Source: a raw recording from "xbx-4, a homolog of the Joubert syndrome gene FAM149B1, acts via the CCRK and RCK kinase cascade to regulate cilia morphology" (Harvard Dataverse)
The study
The authors study XBX-4, the worm homolog of the Joubert syndrome protein FAM149B1, in sensory cilia. They filmed GFP-tagged XBX-4 in live wild-type worms and dyf-18 mutants (DYF-18 is the worm CCRK kinase), in AWA, amphid and phasmid cilia, to make kymographs and measure particle velocities.

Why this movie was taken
It is one of several wild-type AWA recordings. The deposit includes both movies used for kymographs and movies filed as not moving or discarded; which group this one belongs to is not stated, so particle movement should not be assumed. It shows a live head, imaged at the cilia of the AWA olfactory neuron. Grey is XBX-4::GFP from a gpa-4-derived AWA promoter (promoter and tag order inferred from the file name); dendrites and tissue autofluorescence may also appear. One panel, single plane, one channel (488 nm), 0.133 µm per pixel (field about 68 µm wide). 429 frames, 0.262 s apart, 0 to 112.3 s; each is the mean of 3 raw frames 87.5 ms apart, which may blur fast motion. No stimulus is recorded; age, immobilisation and orientation are unknown. Contrast is fixed (gamma 0.73), brightest spots may clip, and bleaching is not corrected. The stack was probably motion-aligned, so shifting black edges and whole-image jumps or rotations may be artefacts.

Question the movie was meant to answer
Where is XBX-4::GFP in wild-type AWA cilia, and do any GFP particles move along them; if so, in which direction and how fast?

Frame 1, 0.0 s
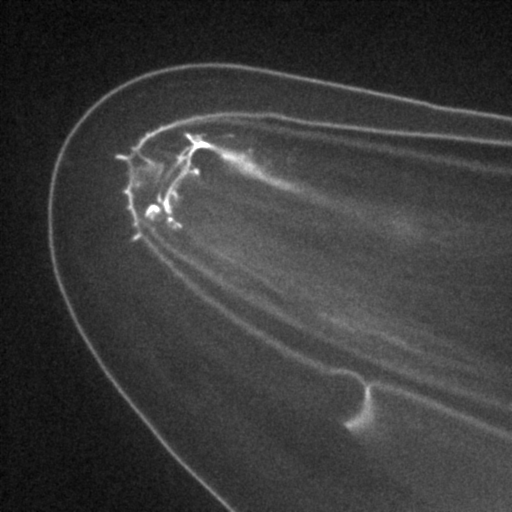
AWA is an olfactory neuron pair whose dendrites run forward to the nose, where each ends in a cilium that divides into fine branches, spreading membrane for odorant receptors and channels. Electron microscopy shows one transition zone and a stalk little over 1 µm long before the cilium breaks into as many as 80 branches (PMC3965213). Cilia make no protein, so the dendrite supplies it. In other C. elegans cilia, kinesin-2 motors carry IFT trains outward and dynein-2 returns them. XBX-4, the FAM149B1 homolog, is studied alongside the kinase DYF-18/CCRK, whose relatives tune ciliary length and transport. The experiment asks whether XBX-4::GFP rides such trains in wild-type AWA, or is held in place or diffuses.

At this moment XBX-4::GFP is concentrated at the front of the neuron. The dendrite comes forward from the rear of the head and leads to a very bright junction. From there branches sweep across the nose for roughly 10 µm, with short side twigs and bright tips, so the protein reaches well into the cilium. Given the short stalk, the junction is probably the first branch point, with the ciliary base a little behind it. A curled bright body beside the far branches may be another branch or part of the partner AWA. The dimmer outlines are probably cuticle autofluorescence. One frame cannot show transport.

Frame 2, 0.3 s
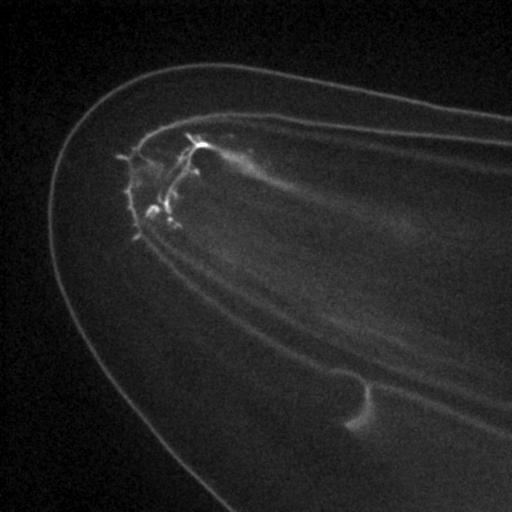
XBX-4::GFP keeps the same distribution in AWA over this quarter second. The bright junction, the branches with their side twigs and tips, and the curled body beside them all hold their positions. The whole image drops to about half its brightness, but the cuticle and the tissue dim with the neuron, so this is a change in illumination and not XBX-4 leaving the cilium; bleaching would not halve every structure in a single step.

With less clipping, the protein looks most concentrated in a compact spot where the branches meet, ahead of a broader, more diffuse stretch of process. That could be a pool near the first branch point of the cilium, though overlapping branches or better focus there could also make it brighter.

The lack of movement says little about transport yet: in other C. elegans cilia, IFT trains travel at roughly 0.5 to 1.3 µm/s, so one would advance only one to three pixels in this time.

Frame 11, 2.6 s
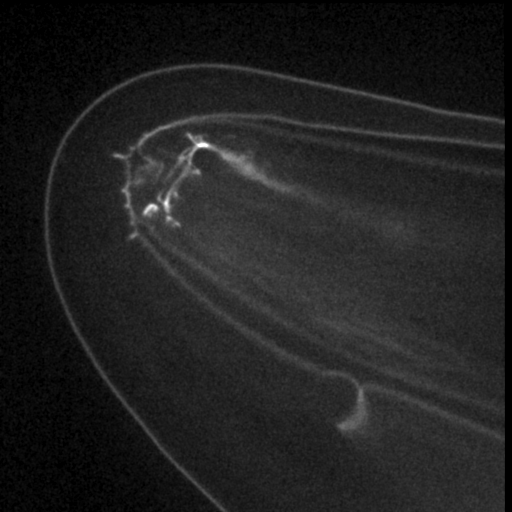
The AWA ending draws back by about 1 µm inside a body wall that hardly moves. The flared projection on the wall stays put relative to the image margin, while the cilium, dendrite and part of the nose tissue shift rearward together and the dendrite's rear tips about 2 degrees toward the projection-bearing wall. The movement builds gradually over 2.3 s. A weak muscle pull on the internal tissue of a live animal is a plausible cause, though no muscle is labelled.

The curled bright body and the nearby branches keep their spacing to within about a pixel or two, so this movement gives no reason to treat the curled body as a separate structure.

XBX-4::GFP keeps its distribution inside the neuron. An IFT train moving at speeds known from other cilia would have covered 1 to 3 µm by now, yet no discrete particle can be followed along the branches. The steady junction and tips fit a largely retained or evenly exchanging pool; faint trains could still be hidden within it.

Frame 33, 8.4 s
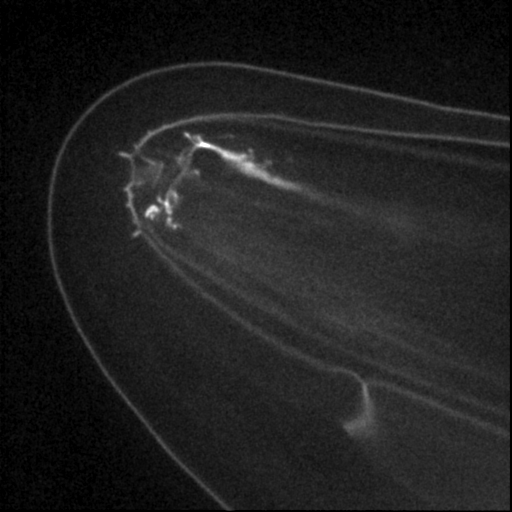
The worm's head probably tilts slightly in depth, bringing a different part of AWA into the focal plane. The neuron changes little until about 6 s. Then, mostly between 6.6 and 7.6 s, the stretch behind the junction turns from a diffuse band into a sharp process about half again as bright over the tissue, while the branches just ahead of the junction lose about a third of their signal. The two changes are simultaneous and no bright front travels between them, which fits tilting through focus better than a rush of XBX-4 from cilium to dendrite. In the same seconds AWA slides about 0.6 µm forward within the body wall and swings by about 3 degrees, so real movement of the head accompanies the refocusing.

Short twigs now line the sharpened stretch, beginning some 3 µm behind the junction. They sit farther back than the short stalk known for AWA, so this part is more likely the swollen dendrite ending at the ciliary base than cilium, although no base marker is present. No discrete particle can be followed, and the focus change limits any test for transport.

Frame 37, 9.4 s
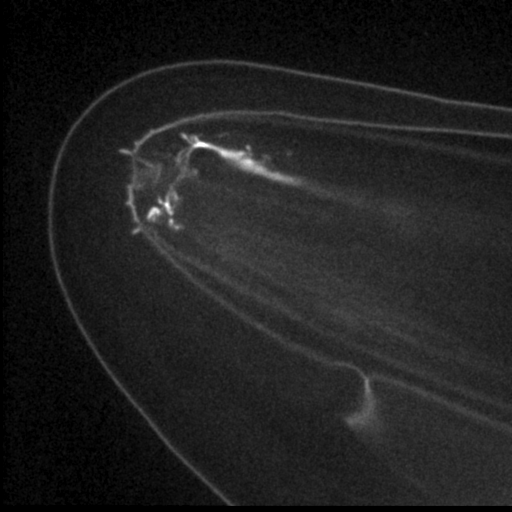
AWA swings and slides forward inside the body wall, while XBX-4::GFP keeps its new distribution. In this second the bright stretch turns by nearly 4 degrees, its rear moving away from the projection-bearing wall, but the opposite body outline turns by only about 2 degrees and the flared projection hardly moves at all. The junction itself advances about 0.8 µm. The neuron therefore moves and bends within its surroundings and is not carried by a rigid turn of the whole head. The image margins stay straight, so alignment did not create the rotation. Weak muscle activity or release of the earlier retreat could drive it.

The sharpened, twig-bearing stretch remains bright, with no front leaving it in either direction. That persistence supports a new focal position and not a passing pulse of XBX-4. A faint bead beside the dendrite turns with the tissue, so it is not transport. The signal still fades toward the rear, either because XBX-4 is less concentrated there or because the dendrite leaves the focal plane. No IFT-like particle can be followed, though one second is a short test.

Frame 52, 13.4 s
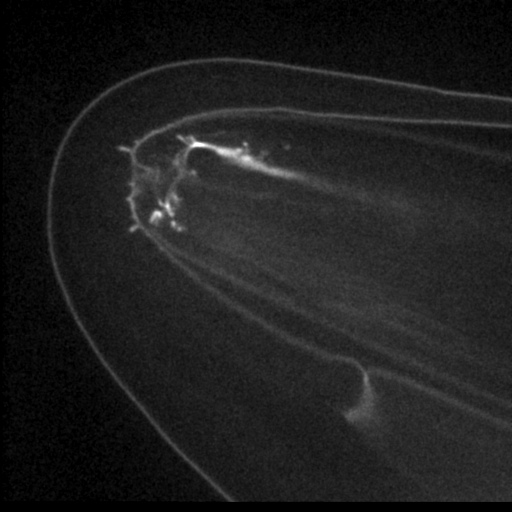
AWA keeps swinging and pushing forward for about 2 s, then rests. The bright stretch turns a further 4 degrees by 11.5 s while the junction advances another 0.4 µm, and then both barely move, which suggests a brief, weak muscle movement or a drift that relaxes. The dendrite's faint rear part turns less than the bright stretch, so the process flexes along its length, and the body wall with its flared projection stays nearly still, so the neuron slides inside it. The branches and curled body keep their place relative to the stretch.

XBX-4::GFP stays concentrated in the same sharpened stretch and its twigs. A faint strand emerges below the dendrite, probably another process or tissue layer entering focus. IFT trains at speeds known from other cilia could have covered 2 to 5 µm, yet no single particle can be followed, and the bead beside the dendrite only turns with the tissue. This favours a largely retained or steadily exchanging pool, without excluding faint trains.

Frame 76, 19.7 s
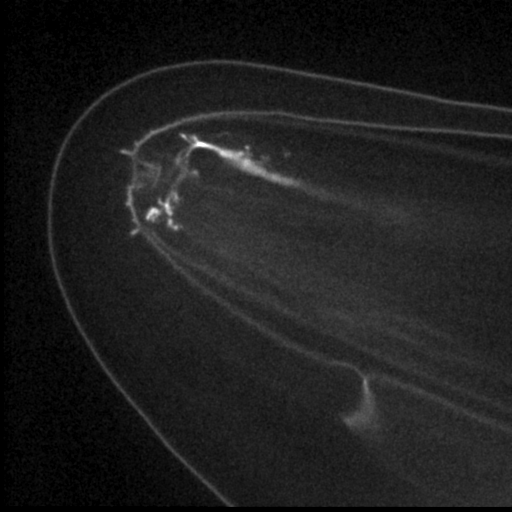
AWA now swings back. After a rest that lasts to about 14.5 s, the bright stretch turns steadily toward the projection-bearing wall and by 19.7 s has undone nearly 5 of the roughly 8 degrees gained earlier. The junction returns about 0.6 µm toward its former distance from that wall but stays advanced. The body outline turns less than the neuron, so internal tissue and wall still move partly independently. Slow elastic recoil or relaxation of an unseen muscle would fit such a gradual return.

The curled body travels with the nearby branches, again giving no support for its being separate. A small loop between the branches and nose surface sharpens while the strand below the dendrite fades, probably another slight focus shift.

XBX-4::GFP keeps its pattern: the knobs hold their spacing, and the bright stretch gives way to faint dendrite at the same place. No single particle can be followed, but brightness fluctuations of a few percent along the stretch drift more often toward the cilium than away, by roughly 0.5 to 1 µm each second. That hints at a faint forward supply running through a mostly steady pool.

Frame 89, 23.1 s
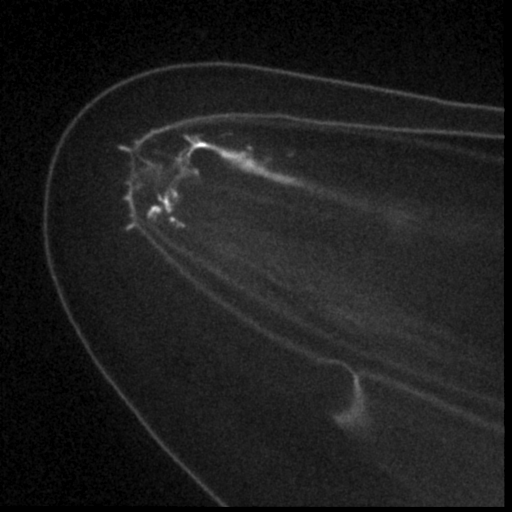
The soft tissue at the worm's nose pulls back relative to the body wall, carrying the AWA cilium with it. The retreat begins around 20 s and by 23.1 s amounts to about 1.5 µm, while the flared projection on the wall stays within about 0.1 µm of its place. The image margin shifts because alignment follows the neuron along this nearly still wall. The dendrite first finishes its slow turn toward the projection-bearing wall, then after about 22 s swings the other way by some 2 degrees. Muscle pulling the pharynx or lips inward is a plausible cause, though no muscle is labelled.

The neuron also deforms. The bend at the junction becomes rounder, a gap opens within the far branch cluster, and the far branches shift about half a micron relative to the stretch, probably through bending and refocusing together. The stretch dims somewhat as it leaves best focus.

XBX-4::GFP keeps to the same bright stretch and branch tips. The bead beside the dendrite moves with the junction, so it shows tissue displacement, and no single particle can be followed.

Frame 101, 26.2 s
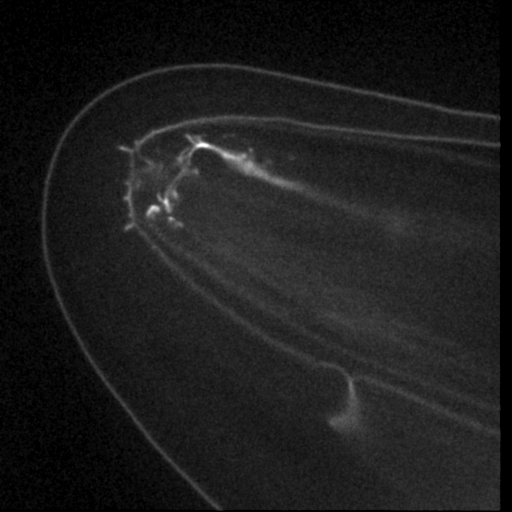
AWA goes on retreating inside the body wall while the neuron swings again. The junction draws back another 0.7 µm from 23.1 to 26.2 s, bringing the whole retreat to about 2 µm since 19.7 s, and the flared projection slips forward relative to it by about a micron. The swing away from the projection-bearing wall ends near 24 s; the bright stretch then turns the other way by about 3.5 degrees. The body outline turns less than the neuron, so the wall does not simply rotate with it. The image margin shifts but does not tilt, which shows that the rotation belongs to the animal. Weak muscle tone or relaxation could drive the turn; I cannot tell which.

XBX-4::GFP stays in the same bright stretch and branch tips. The strand joining the junction to the far branches becomes more continuous, probably through a slight focus change. A diffuse swelling in the faint dendrite moves with the tissue, so it is not travelling cargo. No single particle can be followed over the 1.5 to 4 µm an IFT train might cover, again favouring a retained or evenly exchanging pool.

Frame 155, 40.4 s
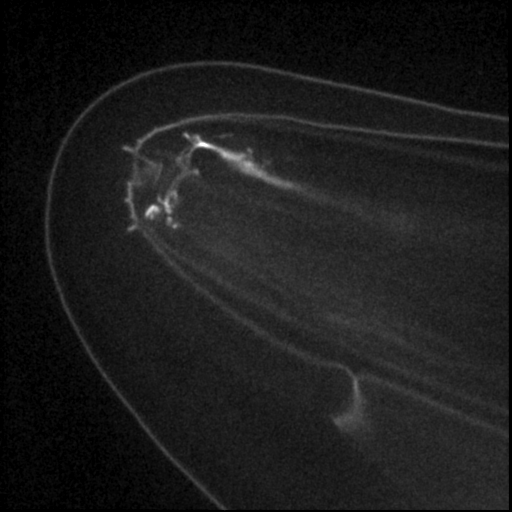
AWA swings out and back, then moves forward again, regaining about half of the ground lost in the pull that began near 20 s. The bright stretch turns about 3.5 degrees further toward the projection-bearing wall by 28 s, holds there to 30 s, and is back near its starting angle by 33 to 36 s. From about 29 s the junction creeps forward by about 1 µm inside the body wall. This partial recovery fits elastic recoil after a weak contraction, though the muscle involved is unseen.

The loop near the nose sharpens and the far branches look more compact, probably through slight refocusing. XBX-4::GFP keeps its bright stretch, twigs and tips, and the dendritic swelling follows the tissue. Frame by frame, no single train stands out, but weak fluctuations along the stretch continue to drift toward the cilium at roughly 0.5 to 1 µm/s, more than away from it. The branch strand ahead shows no such bias. The steady knobs therefore look like a held or balanced pool with a faint forward supply behind it.

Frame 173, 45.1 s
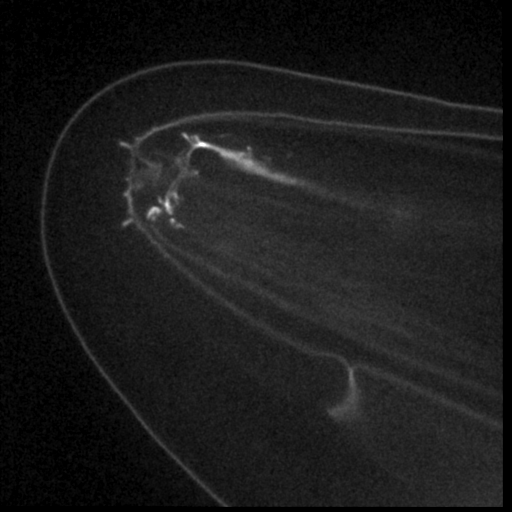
The nose tissue is pulled again, this time mostly sideways. Until about 42.8 s the head barely moves. Over the next 2.3 s AWA shifts about 0.9 µm toward the projection-bearing wall and about 0.7 µm rearward, bringing the flared projection roughly 1.5 µm closer to the junction. The wall moves only about half a micron, so the neuron again slides inside it. The bright stretch swings by more than 3 degrees away from that wall while its rear part turns less, so the process bends. A repeat favours intermittent weak muscle pulls over one passive drift, though the muscle is unseen.

The neuron deforms as before: a gap opens among the far branch tips and the nose loop softens. The swelling in the faint dendrite becomes more compact, which may be focus, and turns with the tissue without travelling along the dendrite.

XBX-4::GFP keeps its bright stretch and tips, and no single particle can be followed.

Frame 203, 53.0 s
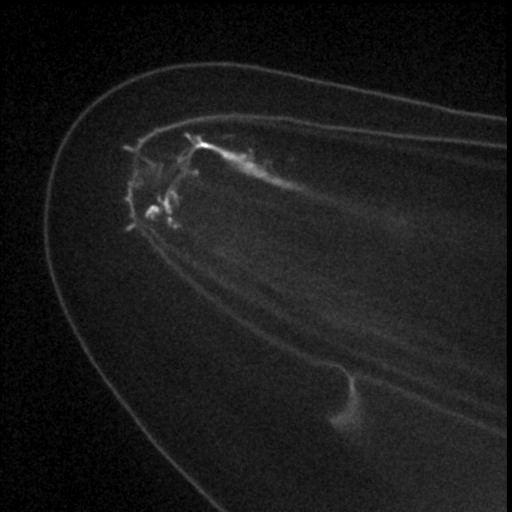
AWA continues its sideways excursion to about 47.5 s and then returns almost completely. The bright stretch first swings about 3 degrees further from the projection-bearing wall, then back by 6 degrees, slowing after about 50 s. The junction moves with it: roughly 0.4 µm more toward that wall, then about 1.4 µm away again, with little change along the head's axis. The wall stays within about 0.5 µm. A pull followed by a decelerating return fits elastic recoil, although active relaxation of an unseen muscle would look the same.

The swelling in the faint dendrite blurs, probably through focus, but keeps its distance from the junction to within about half a micron for 8 s. It is therefore either a stationary local accumulation or a feature of dendrite shape. XBX-4::GFP stays in the same stretch, twigs and tips. No single particle can be followed, but fluctuations within the stretch still move toward the cilium more than away from it, as they did before this pull.

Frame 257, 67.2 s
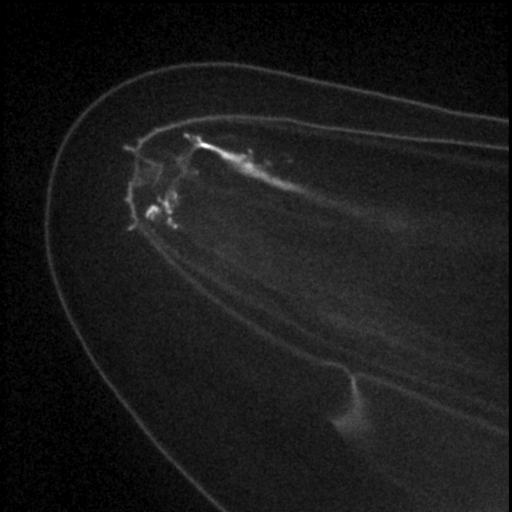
The worm's head is unusually quiet for these 14 s: the bright stretch turns by less than 2 degrees, and AWA drifts only about half a micron forward in the body wall, in the direction of recoil. Earlier retreats began near 0, 20 and 43 s, but none begins here, so they look more like sporadic weak contractions than a regular rhythm.

The main change comes at about 66 s, within a second: the twig-bearing stretch gains about half again in brightness while the strand linking the junction to the far branches loses about a third. The two changes are simultaneous and nothing travels between them, so this is probably another tilt through focus.

XBX-4::GFP otherwise stays in the same knobs, twigs and tips. This quiet period is the fairest test of transport. No bright train crosses the stretch, but faint fluctuations of a few percent drift toward the cilium at about 0.5 to 1 µm/s, and none of similar strength run back. The strand beyond the bend flickers without a preferred direction. XBX-4 therefore looks mostly held or evenly exchanged, with a weak forward flow behind the bend.

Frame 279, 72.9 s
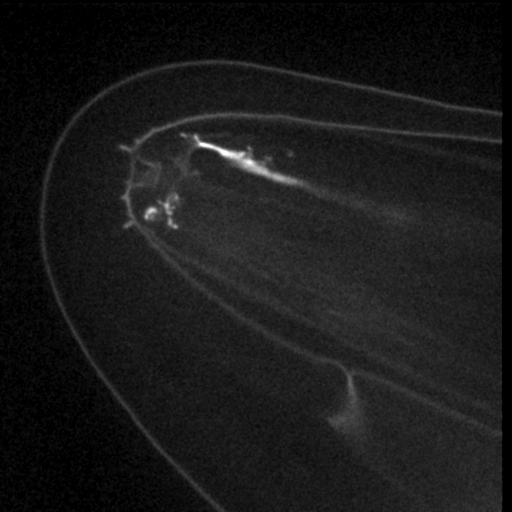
The worm's head stays quiet for most of this interval, then AWA moves in the last second. The bright stretch swings by 2 to 3 degrees away from the projection-bearing wall, but the body outline turns less and the flared projection hardly moves. The junction draws back about 0.7 µm inside the wall, as at 23.1 and 45.1 s but with less displacement so far. This may be the start of another weak pull. If so, its later timing fits sporadic contractions better than a fixed rhythm; the muscle remains unseen.

The refocusing that began at 66 s continues. The twig-bearing stretch ends about half again as bright over the tissue as at 67.2 s, the strand ahead of the junction fades by about a third, and the curled body closes into a more compact spot. The opposite changes occur together and nothing passes between them, so a tilt through focus explains them better than XBX-4 moving back into the dendrite. The bead beside the dendrite still turns with the tissue. XBX-4::GFP keeps the same stretch, twigs and branch tips, and no single travelling particle can be followed.

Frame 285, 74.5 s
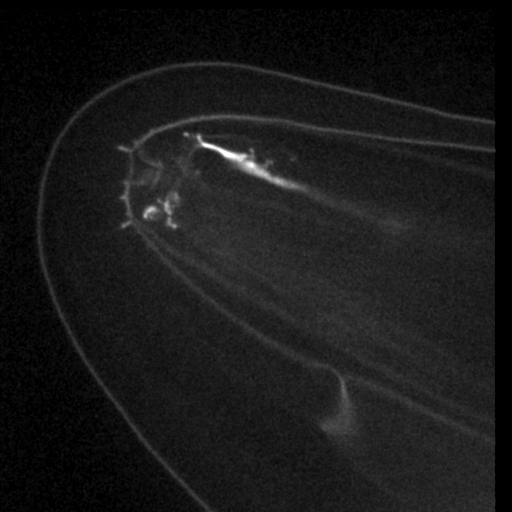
The soft tissue at the worm's nose continues the inward pull suspected at 72.9 s. The flared projection slips forward relative to the junction by about 1.2 µm, most of it by 74.0 s, and the image margin moves with it. AWA therefore retreats inside a nearly still body wall, as at 23.1 and 45.1 s, and also shifts about 0.8 µm away from the projection-bearing side. With onsets near 20, 43 and 72 s the pulls remain irregular, which favours sporadic weak contractions, though the muscle remains unseen.

The dendrite swings back toward the projection-bearing wall by about 3 degrees, the bright stretch together with the faint rear part. The curled body reopens into a crescent and the nose loop loses its outline, repeating the deformation or refocusing of the earlier pulls.

XBX-4::GFP stays in the same stretch, twigs and tips. IFT elsewhere would cover about 0.8 to 2 µm, but no particle can be followed here; the saturated stretch could hide faint ones.

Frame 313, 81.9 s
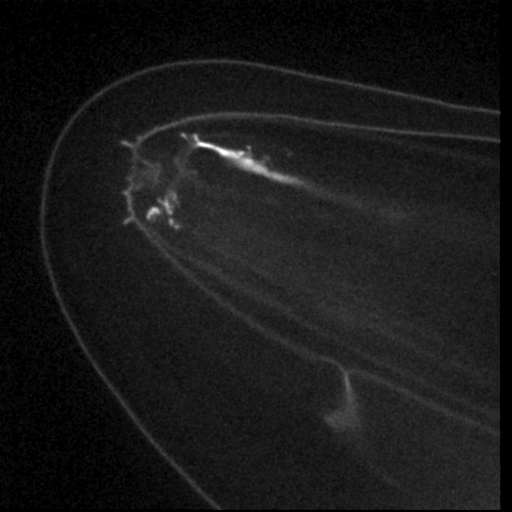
The pull deepens before it relaxes. AWA retreats another 0.8 µm inside the body wall until about 77 s, making roughly 3 µm since 72 s, while the dendrite tilts 3 to 4 degrees further toward the projection-bearing wall. It then comes forward quickly: about 1.5 µm by 79.5 s, when most of the lost ground has been regained, and a little more by 81.9 s. Earlier pulls were also followed by at least partial return, which fits elastic recoil or relaxation of an unseen muscle.

After 79.5 s the neuron swings the other way by about 6 degrees, its rear moving away from the projection-bearing wall. The bright stretch turns more than the body outline, so internal tissue still moves partly independently of the wall.

The twigs and bead beside the dendrite soften while the tissue between nose and far branches becomes clearer, suggesting a tilt through focus, perhaps with some bleaching. XBX-4::GFP otherwise keeps its distribution, and no single travelling particle can be followed.

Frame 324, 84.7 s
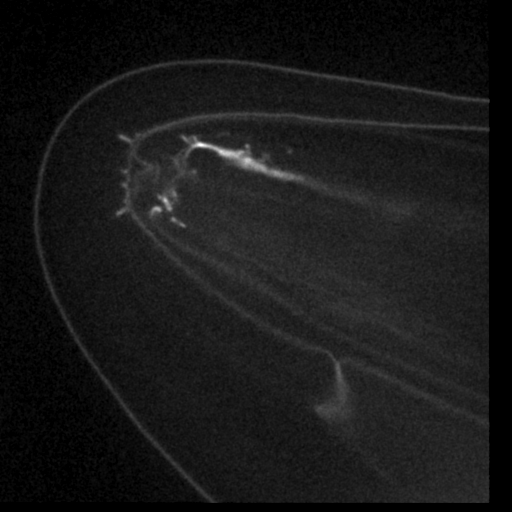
The soft nose tissue begins another weak inward pull while the neuron continues its swing. Little slips until about 82.9 s. Then AWA draws back more than a micron inside the body wall and shifts about a micron toward the projection-bearing side, with the image margin following it. This begins only about 11 s after the previous pull began, which again argues for sporadic contractions, though the muscle is unseen.

The bright stretch turns by 2 to 3 degrees away from the projection-bearing wall, but the projection barely moves, so the wall slides around the neuron. The bend at the junction becomes rounder and the far branches shift about half a micron relative to the stretch, repeating the deformation of earlier pulls. One piece resolves into a short rod, probably helped by refocusing.

XBX-4::GFP stays in the same stretch, twigs and tips. Trains elsewhere would cover about 1.4 to 3.6 µm, yet no particle can be followed; tissue motion makes this a weak test.

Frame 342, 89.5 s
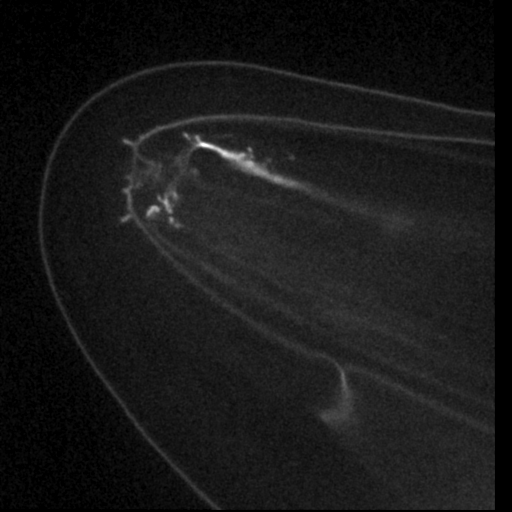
The pull reaches its limit and the soft nose tissue starts to recover. AWA retreats a further 0.3 µm or so until about 86.3 s, the end of a rearward slide of roughly 1.6 µm since 82.9 s. It then moves forward by about 0.8 µm and shifts back about a micron from the projection-bearing side by 89.5 s, while the body wall stays nearly still and the image margin follows the neuron. The bright stretch turns back toward that wall by more than 4 degrees, most of it after 87.9 s. The repeated return is consistent with elastic recoil or relaxation of an unseen muscle.

The neuron turns more than the body outline, so internal tissue again moves partly independently. The far branches close up and the curled body brightens as the short rod softens, suggesting relaxation plus refocusing.

XBX-4::GFP otherwise keeps its distribution. The dendritic swelling holds its distance from the junction to within about half a micron and the nearby bead follows the tissue; no travelling particle can be followed, although fast trains could be missed.

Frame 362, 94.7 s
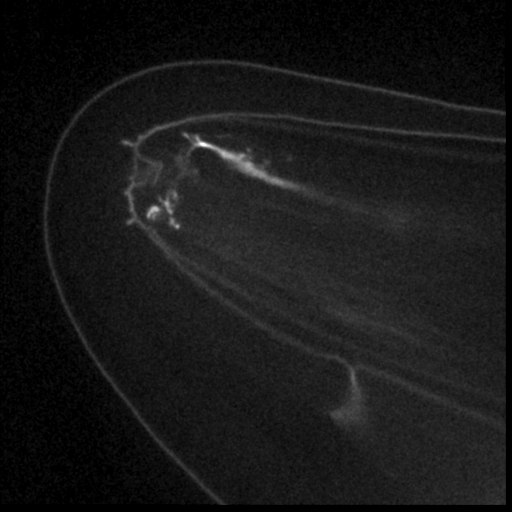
The soft nose tissue completes its return from the latest pull, then shifts sideways. AWA moves about 1.4 µm forward inside a nearly still body wall, almost all of it by about 93 s, and the image margin shifts almost equally. The bright stretch turns by 1 to 2 degrees more toward the projection-bearing wall as it returns and then holds its angle. The forward movement slows as it ends, which fits stretched tissue relaxing against viscous drag, although gradual relaxation of an unseen muscle could look the same. After 93 s the neuron shifts about 0.6 µm toward the projection-bearing wall without retreating.

The angular fold between the nose and far branches and one far branch tip sharpen, while the twigs and nearby bead soften, suggesting another slight refocus. XBX-4::GFP keeps its bright stretch and branch tips, and the dendritic swelling stays at about the same distance from the junction. No travelling particle can be followed, although the moving tissue makes this a weak test.

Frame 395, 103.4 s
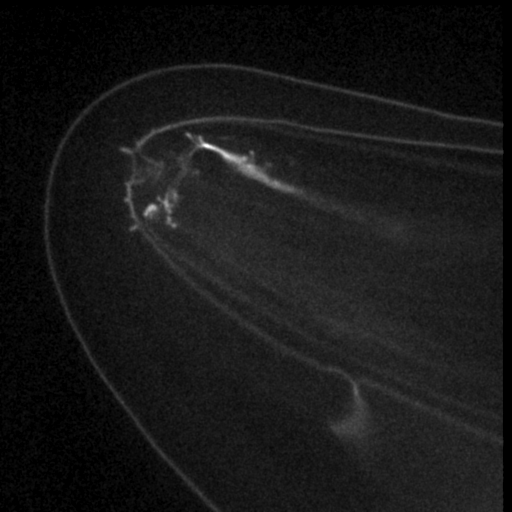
AWA stays nearly still for about 7 s, then begins another displacement after 101.8 s. By 103.4 s the junction has moved about 1.3 µm away from the projection-bearing wall and about 0.5 µm rearward, and the bright stretch has turned more than 2 degrees so that its rear dips toward that wall. The flared projection itself does not move. The neuron therefore slides sideways inside the wall more than it retreats, perhaps from uneven contraction of unseen muscle, and the movement is still under way at 103.4 s.

The far branches and curled body shift by a few tenths of a micron relative to the stretch, opening the bend at the junction slightly. The twigs sharpen while the angular fold near the nose softens, suggesting refocusing.

XBX-4::GFP keeps its bright stretch and branch tips, and the dendritic swelling holds its distance from the junction. No single travelling particle can be followed, but during the quiet seconds faint fluctuations along the stretch again drift toward the cilium more than away from it.

